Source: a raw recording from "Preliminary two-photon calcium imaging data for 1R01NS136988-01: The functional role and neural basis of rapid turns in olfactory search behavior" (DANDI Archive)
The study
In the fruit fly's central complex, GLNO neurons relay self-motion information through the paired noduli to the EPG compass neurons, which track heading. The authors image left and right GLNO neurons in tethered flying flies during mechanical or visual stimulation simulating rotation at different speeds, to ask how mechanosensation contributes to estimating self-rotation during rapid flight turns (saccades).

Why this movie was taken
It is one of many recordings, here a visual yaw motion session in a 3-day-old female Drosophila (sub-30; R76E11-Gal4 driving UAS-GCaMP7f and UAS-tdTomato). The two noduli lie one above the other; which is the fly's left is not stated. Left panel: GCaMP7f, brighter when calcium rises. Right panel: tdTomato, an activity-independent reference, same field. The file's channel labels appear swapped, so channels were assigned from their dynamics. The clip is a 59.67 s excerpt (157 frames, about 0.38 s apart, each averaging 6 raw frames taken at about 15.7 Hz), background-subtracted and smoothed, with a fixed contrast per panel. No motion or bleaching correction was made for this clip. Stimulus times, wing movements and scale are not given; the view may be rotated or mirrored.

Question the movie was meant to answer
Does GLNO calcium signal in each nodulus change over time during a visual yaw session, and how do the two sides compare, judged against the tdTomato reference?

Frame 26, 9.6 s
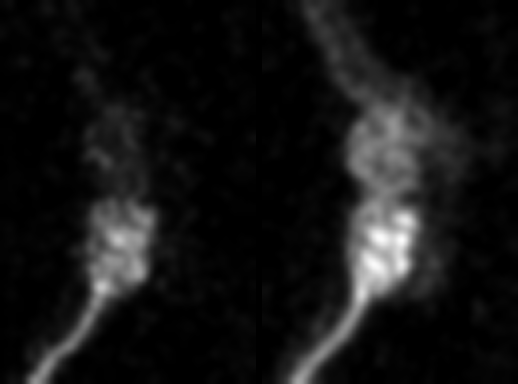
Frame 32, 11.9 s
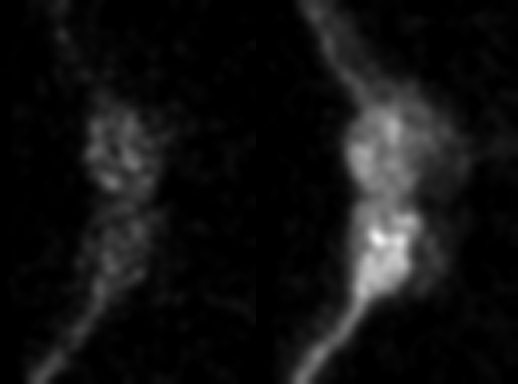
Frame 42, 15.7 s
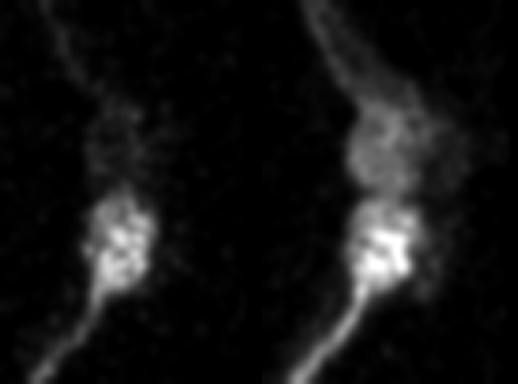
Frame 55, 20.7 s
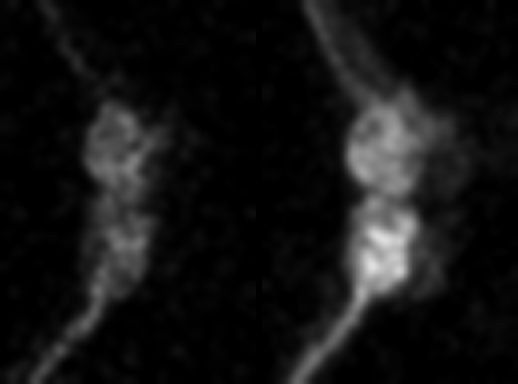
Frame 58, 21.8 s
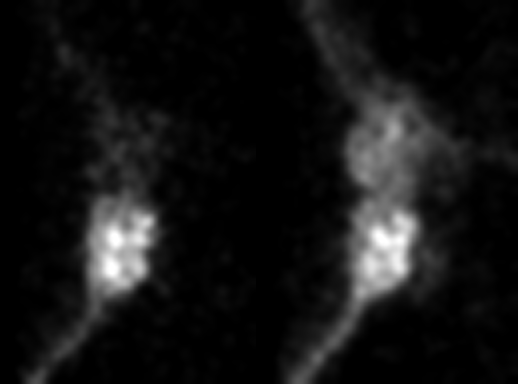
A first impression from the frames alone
The lower side's mid-bout lulls recur about every 12-13 s, as a burst-dip-rebound after most takeovers. Seen: after each main takeover the lower terminals fill, dip and refill. The dips fall near 5.4, 17.8, 30.6, 42.5 and 55.5 s, spaced roughly 12-13 s, like the long upper episodes. The first four come about 3 s after takeover; the last comes later, after the slow handover near 49-50 s. Depth ranges from partial (42.5 s) to almost complete (30.6, 55.5 s), while lower tdTomato persists. Inference: the notes explain each lull separately as a pause, adaptation or steering, but a shared phase suggests one cause, either a fixed stimulus step (stop or speed change) or a stereotyped adaptation-and-rebound response of the circuit. If the stimulus did not change there, the rebound would be an intrinsic GLNO feature. Other dips exist (9.6, 20.7 s) and these were picked after viewing, so the pattern needs an unbiased test.

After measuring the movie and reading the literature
Turn-sensing neuron lulls often share one clock
Turn-sensing neurons in two of three flies shown moving scenes often fell quiet for about a second at the same times after recording start, which suggests that the experiment's stimulus programme, and not an internal rhythm, sets these pauses, although many other pauses did not follow it.

GLNO neurons carry the fly's turning signal into the noduli, one side per direction. The reader noticed that the lower side's active periods are split by brief lulls every 12-13 s. What cannot be tested comes first: the files contain no stimulus log and no wingstroke, so the cause of the lulls is inferred.

The dips are in the pixels at all five times. The lower GCaMP/tdTomato ratio falls from about 0.24 to 0.08-0.17, 12.6 s apart, while tdTomato changes by about 5%. But only 3 of 5 meet a strict burst-dip-rebound rule: one is shallow and one refills weakly. Five further events of the same shape in this movie lie off the clock. The pattern is real but far from the only lull.

The reader left two causes open, a stimulus step or a circuit rebound. Clips were cut from different parts of their sessions, so time since recording start is an independent test. Carrying the main movie's clock to two other visual movies, one of the same fly and one of another (sub-29), lulls fall in 7 of 8 predicted slots, against 10-19% by chance; with the main movie, 10 of 13 in two flies. In the third fly (sub-20) 0 of 4 are on time. Averaged over cycles, the held-out notch is 0.42 of range (p = 0.0003) and 0.40 in the two other flies alone (p = 0.008); it survives raw GCaMP and removal of tdTomato changes. Mechanosensory sessions, under a different protocol, give 0.12 (p = 0.19) and 1 of 10 slots. The left/right alternation itself has a 12.55 s cycle in 4 of 4 visual movies and 0 of 2 mechanosensory ones.

Averaging six raw frames limits timing to 0.38 s and hides faster shape, so 'exactly 33 frames' is no finer than that. Excerpting set which cycles are visible, and the clips are single-plane. None of these would align different clips on session time.

I therefore read the clock-locked lulls as set by the visual programme (about 0.75). A 3.1 s rhythm shared by the visual movies suggests several epochs per cycle with a short stop or speed change between them; this is inference. Off-clock lulls, about half of all events, may be spontaneous or steering-related. Adaptation starting at stimulus onset is not excluded. The nearest opened work, in locusts, compares motion with stationary phases in nodulus-innervating neurons (PMC10175609). What is new is small: brief, mostly two-sided GLNO lulls at shared session times in two flies. If motion in fact continued, the loss of signal would be surprising; I give that 0.13.

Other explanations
Adaptation and rebound timed from takeover, as sole cause of the locked lulls: about 0.08. For: four of five main lags are 2.3-3.8 s; onset-aligned averages dip at 2-4 s, also in mechanosensory movies. Against: 7 of 8 held-out slots in two movies follow the session clock, while lags vary (1.1-4.2 s and more). If takeovers are themselves stimulus-locked, adaptation from stimulus onset would also look clock-locked, about 0.1 as a contributor that these data cannot exclude.

Motion continues, but its speed passes the visual optimum (for example the peak of a sinusoidal velocity): about 0.13. Needs the velocity log.

Stimulus-driven optomotor steering or saccades, with GLNO following the fly's command: about 0.2 as an intermediary, compatible with the main account. Variable depth and opposite-side rises fit. Wingstroke was recorded according to the metadata but is not in the files.

Spontaneous pauses or saccades unrelated to the stimulus: about 0.03 for the locked lulls, but likely for many of the off-clock ones, which are about as numerous (12 of 22 events in the three movies with locked lulls).

Motion, focus, bleaching or clipping: about 0.02; raw, ratio and regressed signals agree.

Chance choice by the viewer: about 0.02, given the held-out counts.

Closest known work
Nearest: PMC10175609 (opened by passages), locust central complex under simulated yaw. Same: yaw motion alternates with stationary phases (5-6 s each), firing is compared between them, and nodulus-innervating CL2 neurons prefer one yaw direction. Different: electrophysiology of CL2 cells; GLNO/TN neurons appear as proposed inputs, and the passages read show no GLNO recording or mid-bout lull.

PMC5440168 (opened by passages): P-EN calcium in the left and right noduli follows rotational velocity in walking flies in darkness. Different cell type and behaviour; no visual script.

PMC10522332 (opened by passages): T4/T5 calcium holds throughout steady motion while turning reverses after about 1 s. It argues against adaptation in the motion detectors but not downstream.

PMC6283239: abstract only.

Left as new: calcium evidence in GLNO terminals of two flies for brief, mostly two-sided lulls at shared session times. No general claim of novelty beyond the papers searched.

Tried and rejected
My first version claimed the lulls in three flies. The per-event count does not support this: sub-20 has 0 of 4 within 0.4 s and 1 of 4 within 0.8 s, with minima off by +0.4, +0.8 and -0.7 s and one slot that is a takeover. The claim is now two flies, with sub-20 supporting only the cycle and the averaged notch (its own best phase is +0.4 s).

The upper-side mirror notch was dropped (p = 0.13 without sub-20). A fold at 12.46 s with phase counted from session zero showed no notch; anchored at 130.0 s the notch survives 12.45-12.75 s, so that failure was a phase offset. Onset-aligned averages suggested dips after takeover, but with few onsets mixed with ordinary bout ends. Unfolded same-time correlation of lower minus upper was moderate (0.35-0.62 at lag 0), and louder-side activity correlated little (-0.01 to 0.31). The main lower trace alone is only marginal at 12.55 s (p = 0.067), and its main-movie notch is exceeded at 5.5% of phases. At 3.16 s the sub-20 phase differs from the other three movies.

